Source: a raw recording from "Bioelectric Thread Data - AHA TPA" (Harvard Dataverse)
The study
Fibrin threads seeded with human iPSC-derived cardiomyocytes (WTC-GCaMP6f line) and 5% cardiac fibroblasts, meant to carry excitation between pieces of heart tissue. The collection compares fabrication and culture conditions; this thread was in RPMI/B27 (inferred from file names).

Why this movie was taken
One of repeated, non-independent trials on one thread, unpaced or paced at different rates. Four panels show one field. Top: voltage-dye camera (di-4-ANEPPS), raw at left, -dF/F (0-2%) at right; dominated by motion and vibration, not a reliable voltage readout. Bottom: GCaMP6f, raw at left, dF/F (0-15%) at right, bright = higher calcium. Channel identities are inferred. Colour runs black-purple-orange-pale yellow, against a running baseline (2 s top, 4 s bottom), lightly smoothed, damped in dim areas. Trigger: 13 pulses, first at 0.29 s, then every 0.625 s; site logged as "top right". A stimulus does not imply a response. 409 frames of 20 ms (averaged from 1 ms), 0-8.18 s, whole recording; 60 µm per original pixel, enlarged 2x. Motion is uncorrected: edge flicker can be movement, glow beside tissue scattered light. Use of a contraction blocker is not recorded.

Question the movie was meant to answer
Does calcium change along the thread during 1.6 Hz pacing, where, and with what timing relative to the stimuli?

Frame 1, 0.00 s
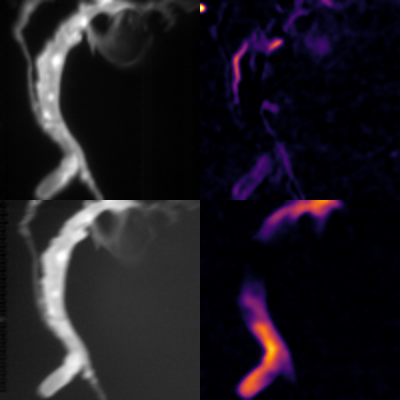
This fibrin thread is a strand of human iPSC-derived cardiomyocytes with a few cardiac fibroblasts, built to carry excitation between pieces of heart tissue. In coupled cardiomyocytes, gap junctions pass depolarising current from cell to cell. Each action potential opens L-type calcium channels, the entering calcium triggers release from the sarcoplasmic reticulum, and the myofilaments contract until SERCA and the sodium-calcium exchanger clear the calcium. GCaMP6f reports this transient, lagging the voltage slightly. Pacing at 1.6 Hz will test whether each stimulus starts a transient near the electrode and whether it travels along the whole thread.

The thread is already active before the first recorded pulse, due at 0.29 s. GCaMP6f shows raised calcium in the upper arch and, more strongly, in the lower bend and its stubby branch, while the middle stretch between them is near baseline. That middle stretch is bright in the raw image, so tissue is present there; its cells are simply not at high calcium now. The thread is therefore not in one uniform phase: two foci, or two waves at different stages, could each give this pattern, and one frame cannot show whether calcium is rising or falling. Spontaneous beating is possible, but unpaced recordings of this thread show it firing only once in about 8 s, so activity left over from earlier pacing is the likelier source. The edge-hugging signal in the voltage channel fits movement better than depolarisation.

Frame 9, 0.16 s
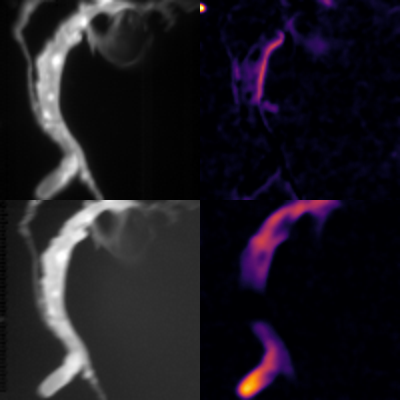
Calcium activity is moving down the thread, from the upper arch toward the lower branch, before the first recorded pulse. Cells below the arch switch on in sequence, and the GCaMP6f front enters the formerly quiet middle stretch. Ahead of it, cells of the lower thread recover in the same order: the upper lower-thread cells fade first, then the bend, while the branch tip brightens. This favours two successive waves, the older one ending in the branch, over two separate foci.

Front and tail each cover about 3 mm in 0.16 s, roughly 2 cm/s, which is slow for cardiac tissue. Probably gap junctions relay excitation through weakly coupled or partly recovered cells, while SERCA and sodium-calcium exchange clear calcium behind. A source beyond the arch is likely. No recorded pulse can have started these waves, but pulses delivered before the recording could have, as could a spontaneous focus. The voltage-channel signal shifts from the outer to the inner edge of the upper thread, as expected if contraction moves it sideways.

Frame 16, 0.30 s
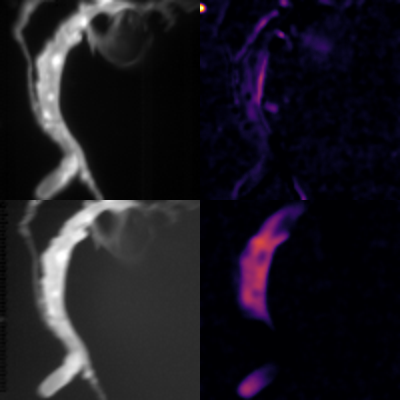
The second wave keeps travelling down the thread while the older one dies out in the branch, so neighbouring segments are activating and recovering in turn. Cells of the middle stretch raise GCaMP6f and the front nears the narrowing lower thread, advancing about 2.4 mm in 0.14 s, or 1.7 cm/s, still slow. The front leads along the inner edge, perhaps because the curve is shorter there. Behind it the far arch recovers first, as calcium is cleared in the order it rose. The branch tip, last to be activated, is now fading too.

Two spots within the active stretch respond weakly. They match bright clumps in the raw calcium image, probably cells or debris with high static fluorescence that dilutes dF/F.

The first pulse was due 10 ms ago, too recently to judge. No new calcium rise appears at the recovering upper end, and the ongoing wave predates the pulse.

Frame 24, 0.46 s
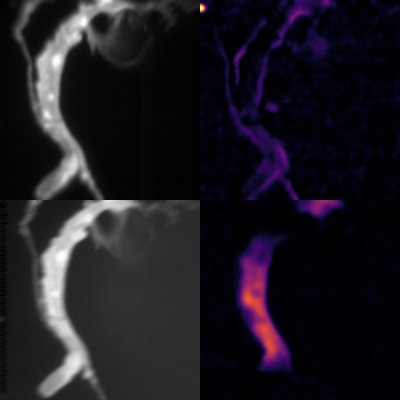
The second wave reaches the bend at the branch junction while another calcium rise begins at the far upper end of the thread. Cells of the narrowing lower thread raise GCaMP6f in sequence, the front covering about 3.5 mm in 0.16 s, again near 2 cm/s, while the arch cells behind it recover. The branch tip has returned to baseline, ending the older wave before the next front arrives. Whether its cells are excitable again will show when that front enters the branch.

The new rise appears faintly near 0.38 s, is clear by 0.40 s, and spreads along the arch toward the main thread. It begins about 0.1 s after the first pulse, close to the logged electrode site, so the pulse may have excited recovered cells at or beyond the field edge. It could equally be the next beat of the earlier rhythm; later pulses must show whether this delay stays constant.

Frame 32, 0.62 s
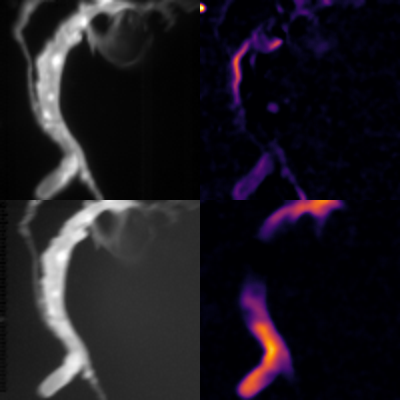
The second wave enters the branch and activates it out to the tip, so these cells have recovered enough to fire again after the older wave. GCaMP6f rises first at the branch base, then reaches the tip by about 0.58 s, with the bend now brightest. The delicate strand beyond the bend shows little calcium signal, but it is too dim to say that conduction fails there.

The new rise at the upper end is now clearly a third propagating wave. Its front advances along the arch by about 3 mm in 0.16 s, again near 2 cm/s, while cells behind it keep brightening. Between this front and the second wave's retreating tail lies a stretch of several millimetres at baseline, where cells have cleared their calcium and are probably excitable again. With two waves sharing one thread, slow conduction makes each wave outlast the interval between beats. No second pulse was due, so the stimulus question stays open.

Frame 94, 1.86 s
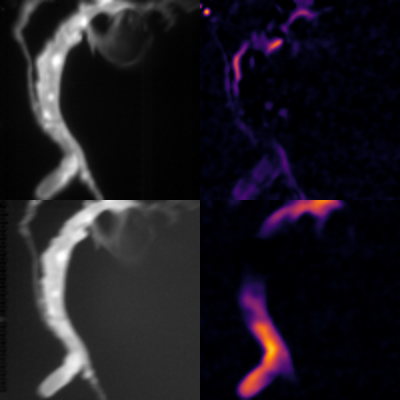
The main thread is firing one calcium wave per stimulus interval, in the same direction each time. Two beats on, GCaMP6f shows nearly the same wave positions and brightness as at 0.62 s, so cells clear their calcium and recover before the next front, with no visible alternans or block. The upper end fades to baseline, then restarts about 0.1 s after the second and third pulses, matching the first-pulse delay. A front takes roughly 0.75 s from there to the branch tip, longer than the 0.625 s interval, so two waves share the thread.

This repeatable delay favours pacing capture near or beyond the upper field edge. A spontaneous rhythm of nearly the same period is still possible. The 0.00 s pattern fits the same cycle, so pacing probably began before recording.

The thin strand beside the arch behaves differently. One spot on it raises calcium from about 0.8 s, and the rise creeps along the strand away from the thread's middle, reaching its upper end near 1.4 s and fading there by about 2.1 s as no other beat does in this interval. The raw GCaMP6f signal brightens without the paired bright and dark edges of a shift, so this is probably a slow, separately timed transient in cells poorly coupled to the thread.

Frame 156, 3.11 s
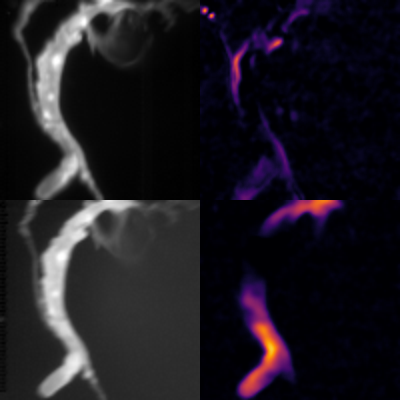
The thread keeps conducting one calcium wave per stimulus interval, with no sign of fatigue or block. GCaMP6f shows the same two waves in the same places as at 1.86 s: a new one entering the arch, the older one filling the bend and branch. The intervening beat, at 2.49 s, also matches, so successive beats show no visible alternans, a stronger test than my earlier comparison of beats two apart.

The upper end is at baseline at 2.87 s and active again by 2.95 s, 0.08-0.16 s after the fifth pulse. An independent rhythm would have to match the pacing period to within about 1% to drift so little, so capture at or beyond the field edge is now more likely, though only a pause or rate change would prove it. Each segment returns to baseline before the next front, so SERCA and sodium-calcium exchange are probably keeping pace with calcium entry and release. The voltage-channel edges differ slightly while calcium does not, again fitting motion.

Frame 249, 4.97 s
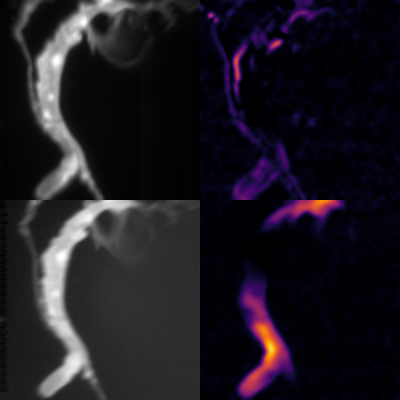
The thread holds the same steady rhythm, still conducting one calcium wave per stimulus interval toward the branch, with no visible weakening or dropped beat. GCaMP6f wave positions closely match those at 3.11 s and 4.35 s, and the middle-stretch front still advances at about 1.9 cm/s. The eighth pulse was due at about 4.67 s; the upper end is at baseline at 4.73 s and faintly active at 4.81 s, again fitting capture.

The branch tip shows how little spare time each cell has: its calcium is still falling at 4.73 s, baseline at 4.81 s and rising again by 4.97 s. Cells there therefore rest only briefly, so faster pacing would probably let beats overlap or fail. The running baseline could hide a slow rise in resting calcium. The bend and branch give larger relative signals than the middle, possibly from stronger transients or less static fluorescence.

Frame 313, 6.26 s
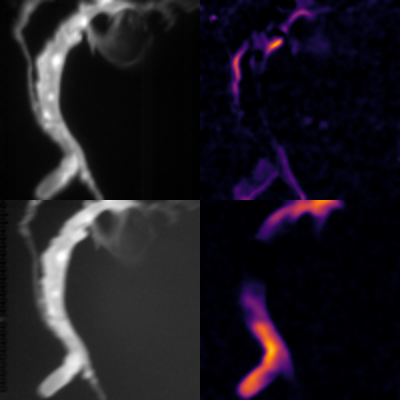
The thread is still locked to the pacing period, sending each wave from the arch to the branch without visible slowing, block or alternans. The tail sits slightly further along and the branch tip is brighter than at 4.97 s, but this frame falls 40 ms later in its cycle; at 5.63 s, the same phase one beat earlier, the tissue looks nearly identical. The tenth pulse was due at about 5.92 s: the upper end is at baseline at 6.01 s and active by 6.09 s, so the delay has not drifted over nine intervals.

At 6.01 s nearly one whole wave is visible, with cells holding raised calcium over roughly 9 mm. At about 2 cm/s that means about 0.5 s per cell out of each 0.625 s beat, agreeing with the short rest at the branch tip. Calcium need not be fully cleared for sodium channels to recover, so this rest limits relaxation more directly than excitability.

A separate scrap of dim tissue at the field's edge, on the side logged for the electrode, gives a single faint transient from about 5.4 to 5.9 s. It has not fired with the earlier beats and is quiet again at the next one, so it is probably not driven one-to-one and may have its own slow rhythm.

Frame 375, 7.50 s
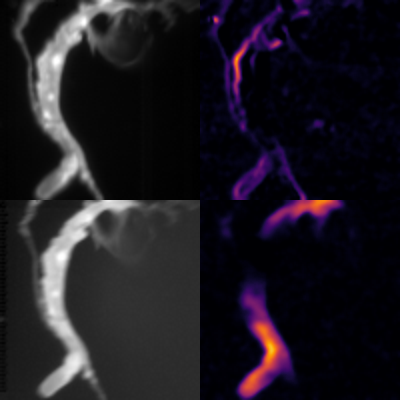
The thread remains entrained two beats later, with each wave still travelling from the arch to the branch at the same pace. GCaMP6f at 7.50 s closely matches 6.26 s and the intervening beat at 6.88 s, so no alternans, slowing or block has developed. The twelfth pulse was due at about 7.17 s; the upper end has recovered by 7.26 s and is active again by 7.34 s, a delay that still fits capture.

Small projections from the arch's inner edge light up as the wave passes and fade with the neighbouring thread, so they are probably coupled tissue excited from the side, or partly scattered light, rather than separate pacemakers.

The thin strand beside the arch fires again. Calcium rises at the same spot from about 7.05 s and then higher up the strand by 7.3-7.4 s, repeating the order seen near 1 s, about 6.3 s earlier, with nothing in between while the main thread beat ten times. It covers about 1 mm in roughly 0.25 s, well below the main thread's speed, and the raw signal brightens without shifting sideways. The strand therefore probably holds excitable cells that are weakly joined to each other and not driven by every beat of the thread.

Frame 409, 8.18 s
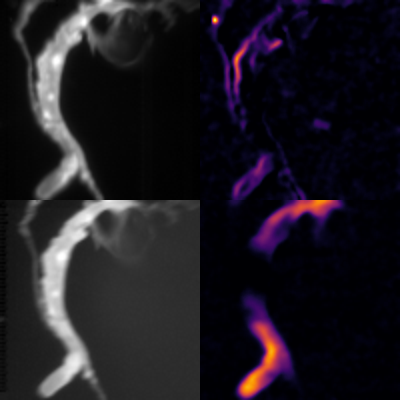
The thread stays entrained to the end of the recording: the older wave clears from the branch by 7.96 s, and the twelfth pulse's wave runs through the bend and refills the branch by 8.18 s. The pattern sits about 1 mm further along than at 7.50 s only because this frame falls about 55 ms later in its cycle, which at 2 cm/s predicts that shift.

The thirteenth pulse was due at about 7.79 s. The upper end is at baseline at 7.84 s and active by 7.96 s, again compatible with the earlier 0.08-0.16 s delay, and this last wave has only rounded the arch when recording stops. Calcium at the upper end therefore follows the stimuli one-to-one and each earlier wave travels on to the branch. Recording stops before the first missing pulse would fall at 8.41 s, so within this movie capture is strongly supported rather than proven.

The thin strand finishes its own slow event. Its middle returns to baseline while its upper end rises from about 7.6 s, peaks near 7.9 s and is still fading at 8.18 s, as it did after the first strand event. This order follows the strand and spans more than one beat of the thread, so it is probably slow conduction among the strand's own cells.

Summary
The thread works as a one-way conducting cable of coupled iPSC-derived cardiomyocytes during pacing. Gap junctions probably pass excitation along it; in each cell, calcium entry and sarcoplasmic-reticulum release produce a transient that GCaMP6f reports, and SERCA and sodium-calcium exchange clear it.

At 0.00 s, before the first recorded pulse, the thread already carries two waves: one in the arch, one in the bend and branch. By 0.46 s the arch wave has reached the bend and a new one enters at the upper end; the branch, quiet at 0.46 s, fires again by 0.62 s. This cycle repeats to 8.18 s, with near-identical patterns at 1.86 and 6.26 s. At the bend, the kymograph shows one transient every 0.625 s, with no dropped beat or visible alternans.

Conduction is slow, about 2 cm/s if the field is 12 mm wide as logged, and cells hold raised calcium for about 0.5 s of each beat, so two waves often share the thread. Edge signals in the voltage channel probably reflect contraction-driven movement.

Two dim pieces of tissue do not follow the beat. The thin strand beside the arch fires twice, from about 0.8 and 7.05 s, each time spreading slowly to its upper end; a scrap at the electrode-side edge of the field fires once, at 5.4-5.9 s.

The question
Calcium does change, along the whole bright thread from arch to branch tip. It starts to rise at the upper end about 0.1 s after each of the 13 pulses, is half-risen at 0.16-0.17 s, and reaches the tip about 0.76 s later. The 0.46 s frame shows a new wave entering; 0.00, 1.86 and 6.26 s show the repeating phase.

This movie answers where and when clearly, but causation only partly: it has no pause or rate change, the initiation site is at or beyond the field edge, and the 0.00 s waves suggest pacing began earlier. Companion recordings of the thread strengthen the case for capture. Unpaced, it fired once in about 8 s, from the lower middle, with the wave running up toward the arch. At 1 Hz it answered every pulse and at 2 Hz every second pulse, with a similar upper-end delay (half-rise 0.12-0.17 s), so each wave probably comes from the pulse just before it. Whether the strand beyond the bend conducts remains unresolved.

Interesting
1. Conduction is slow and depends on rate: crossing the thread takes about 0.76 s here but 0.58 s in the 1 Hz companion. Incomplete recovery between beats probably explains part of this; hiPSC-cardiomyocyte layers also conduct more slowly at faster pacing and at room temperature (PMC9830584). Weak coupling or immature sodium current may explain the rest. The rate effect is well supported; the causes are guesses. Combine connexin-43 staining, temperature control and a motion-suppressed voltage recording.

2. At 1.6 Hz cells are at baseline for only about 0.13 s per beat, and in the 2 Hz companion the visible thread answers alternate pulses. The thread therefore works near its upper rate limit, somewhere between 1.6 and 2 Hz. Where the missing beats fail is unknown, since the upper end misses them too. Step the rate between these values with the pacing site in view, using a fixed baseline to reveal any rise in resting calcium.

3. The thin strand fires about once in ten thread beats. The raw calcium image brightens without a sideways shift, so a real transient is likely; a pacemaker of its own, or occasional entry of excitation from outside the field, could drive it. Record for minutes, then cut the strand from its neighbours and see whether its rhythm persists.

